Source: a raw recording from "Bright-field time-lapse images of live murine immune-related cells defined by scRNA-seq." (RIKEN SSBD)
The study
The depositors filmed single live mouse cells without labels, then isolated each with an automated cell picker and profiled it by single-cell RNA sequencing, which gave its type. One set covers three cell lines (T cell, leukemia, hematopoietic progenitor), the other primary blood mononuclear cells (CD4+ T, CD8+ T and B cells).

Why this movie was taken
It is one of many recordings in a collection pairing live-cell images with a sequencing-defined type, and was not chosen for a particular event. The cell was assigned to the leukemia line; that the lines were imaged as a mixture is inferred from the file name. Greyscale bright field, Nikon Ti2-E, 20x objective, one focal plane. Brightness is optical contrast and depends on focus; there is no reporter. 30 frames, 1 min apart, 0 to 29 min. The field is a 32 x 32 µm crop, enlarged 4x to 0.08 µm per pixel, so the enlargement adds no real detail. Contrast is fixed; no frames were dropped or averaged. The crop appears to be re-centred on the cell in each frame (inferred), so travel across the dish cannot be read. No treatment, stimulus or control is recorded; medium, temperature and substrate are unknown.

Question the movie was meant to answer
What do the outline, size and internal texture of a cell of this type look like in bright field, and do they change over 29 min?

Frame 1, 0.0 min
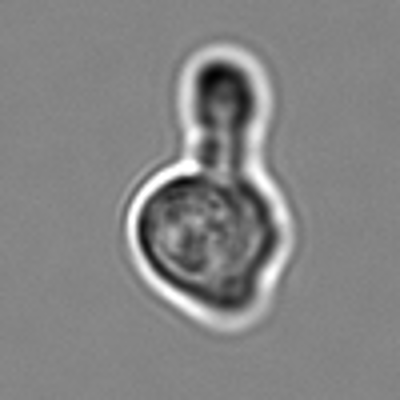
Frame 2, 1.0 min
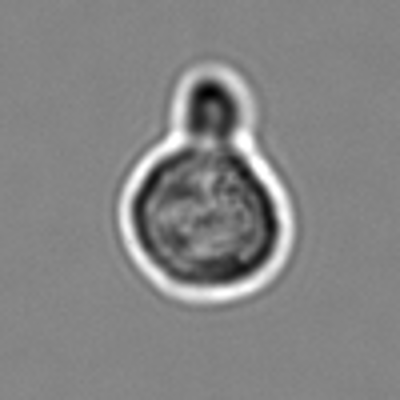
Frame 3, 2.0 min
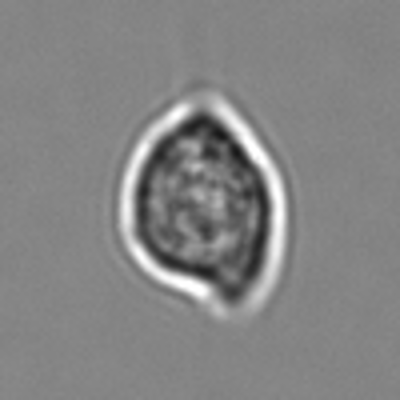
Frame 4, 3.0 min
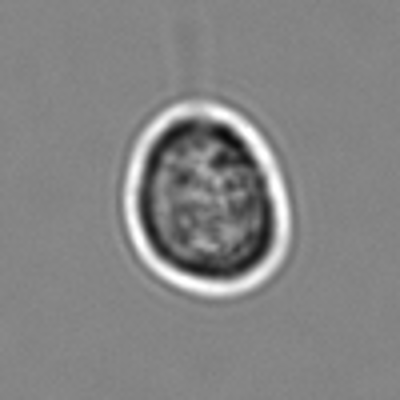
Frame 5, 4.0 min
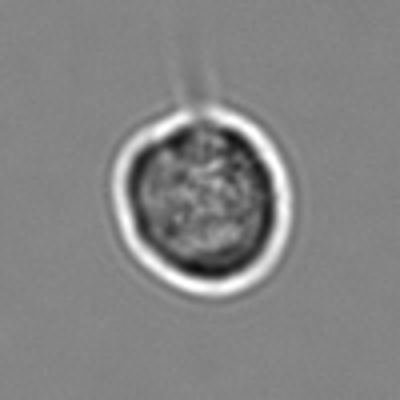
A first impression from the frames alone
Nearly all large protrusions leave from one sector, which creeps slowly round while the interior reshuffles. Seen: the stalk (0-1 min), faint strip (2-5), lobed cap (6), cap (8-9), cone (10), film (14) and beaded process (22) all point into one sector of roughly 60-70 degrees. By eye, their direction shifts steadily one way, from straight along the original stalk axis to well to one side of it. The short process at the opposite pole at 2 min, the side shoulder at 16 min, one of the two traces at 24 min and the swelling at 27 min are exceptions, all of them small. Over the same time the internal mottling often cannot be matched between frames. Inference: the notes moved from a persistent weak site to sites arising all round the cortex, but the larger events keep a memory of direction lasting over 20 min. This could be an internal polarity axis (centrosome, uropod or cortical scar) turning slowly with the cell. It could also be a fixed outside cue, such as an adhesion, a neighbour outside the crop, or medium drift.

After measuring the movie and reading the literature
A blood-cancer cell's big bulges share one side
One mouse leukemia cell pushed its large bulges out of the same side for 22 minutes, but this is only three or four separate episodes in one cell, small bulges later came from elsewhere, and the one comparable cell bulged in many directions.

Two limits come first. This is one cell with three or four protrusion episodes, and the tests that could show a cause (a cortex or centrosome label, the uncropped field, many cells) cannot be run on this material.

A rounded mouse leukemia cell throws out a stalk, a lobed cap, a cone, a thin film and a beaded process over 22 min. 11 of 13 segmented protrusions lie within 55 deg, moving from 84 to 139 deg, and in all 8 frames with a protrusion of at least 2.5 um the largest is in that arc. An independent profile of light outside the halo agrees. So the shared side is real in the pixels. The shift is less steady than claimed: 3.4 deg per min up to 10 min, none between 14 and 22 min.

What goes against it: 5 of 18 strong outside signals lie elsewhere, including all 4 after 22 min, though all are small. Three or four episodes cluster with p of 0.045 or 0.011, chosen after the fact; p becomes 0.22 with one small spike and 0.54 with all small bulges. Stalk, strip and cap at 0-6 min may be one structure, and no lag beyond 7 min shows memory by shuffle test. A single focal plane, 1-min sampling and a tight crop could hide protrusions pointing up, short blebs and a neighbour. Re-centring cannot rotate the cell, and brightness is stable.

The interior does lose its pattern: frames 1 min apart correlate no better than frames 12 min apart, by a method that recovers a synthetic rotation. Body rotation therefore cannot be measured. The one granule, visible from 21 min, moves the other way, irregularly.

The one fair comparison, plate7_4 of the same line, spans at least 210 deg in any 8 consecutive protruding frames and turns about 8 times faster. The behaviour is thus not shown to belong to the line. The other four opened movies are too quiet or in contact.

I favour a regional bias of blebbing that wanders (0.45), with chance plus one long structure close behind (0.3). A random walk of the cell's own step size accounts for the spread without directed rotation, though the step comes from the same data. An outside tether or an internal axis stays open. Sequential blebs from one region are described in drug-treated leukemic T cells (PMC2808253), while blebs in zebrafish progenitors are poorly oriented (PMC5010735). What is left as new is one angle record. The dataset record has no protrusion analysis. The next step is angle records from many blebbing cells in the deposit, tested by episode.

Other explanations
1. Coincidence plus one long-lived structure (about 0.3). For: stalk, strip and cap at 0-6 min may be one structure, so the similarity within it is no evidence of memory; p 0.01-0.05 before post hoc choice and lost when small bulges are counted. Against: the 8-10, 14 and 22 min events still fall in the arc.
2. Fixed outside cue: tether, adhesion, neighbour beyond the crop or flow (about 0.15). For: the strip at 2-5 min is out of focus and runs towards the crop edge. Against: no strip later, and the direction changes about 40 deg by 14 min. Not testable: uncropped field absent, and opened movies are from other plates.
3. Internal polarity axis turning with the cell (about 0.1). For: bulges also near the opposite pole; axial resultant 0.80 over 18 autocorrelated signals. Against: no stable uropod; rotation unmeasurable from texture; the one granule, seen from 21 min, moves from 0 to -69 deg by 29 min, opposite to the sector's drift, with a back-step to -10 at 26 min and radius 1.8-4.3 um, so it is not a rigid marker.
4. Artefact of processing (under 0.02 for the large protrusions). Background is stable within 1 grey level, halo within a few per cent. Re-centring translates and does not rotate; frames are not averaged. What excerpting can do: one focal plane hides protrusions pointing up or down; 1-min sampling misses short blebs and cannot prove continuity; the 32 um crop hides neighbours. These could make the record look more one-sided than it was.

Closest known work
PMC2808253 (passages opened), the nearest: in nocodazole-treated CCRF-CEM leukemic T cells 'sequential membrane blebs could extend in one region of the plasma membrane'; uropod proteins stay in one patch. Same: repeated blebs from one region of a leukemic lymphoid cell. Differs: human, drug-treated, chemokine-stimulated on ICAM-1, migrating. Left as new: only a record of protrusion angle over 22 min with a slow shift, in 1 cell.
PMC5010735 (passages opened): zebrafish mesendoderm; blebs poorly oriented in runs (0.187), random in tumbles. Same: protrusion angles quantified. Differs: migrating in an embryo.
PMC7010256 (passages opened): some chronic lymphocytic leukaemia cells polarise spontaneously. Differs: no angle sequence in the passages read.
PMC5532237 (one abstract passage opened): bleb sites predicted from geometry and an adhesion gradient in Dictyostelium.
PMC9337749 (opened, keyword search had no match; abstract read): review of bleb positioning.
PMC4328143, PMC6805013 (abstracts only, not opened): stable-bleb polarity; processive bleb-based protrusion under confinement.

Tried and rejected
Frame-level Spearman and shuffle tests were rejected as proof because consecutive frames share protrusions; with the 1.5 um cut the shuffle test found no significant directional memory in the main movie at any lag (p 0.10-0.83), and with the 2.5 um cut only up to 7 min (p 0.01-0.03), not beyond. Texture rotation tracking works on a synthetic rotation but gives nothing above null here. The granule is not a rigid marker. The outline maximum is unreliable where a protrusion breaks the halo, so the centroid of outside signal was used. Directed rotation was dropped as unneeded. plate14_60 cannot be segmented as one cell. Segmentation of plate11_12 depends on the threshold (5, 14, 25 frames with detections), so its resultant was not used.

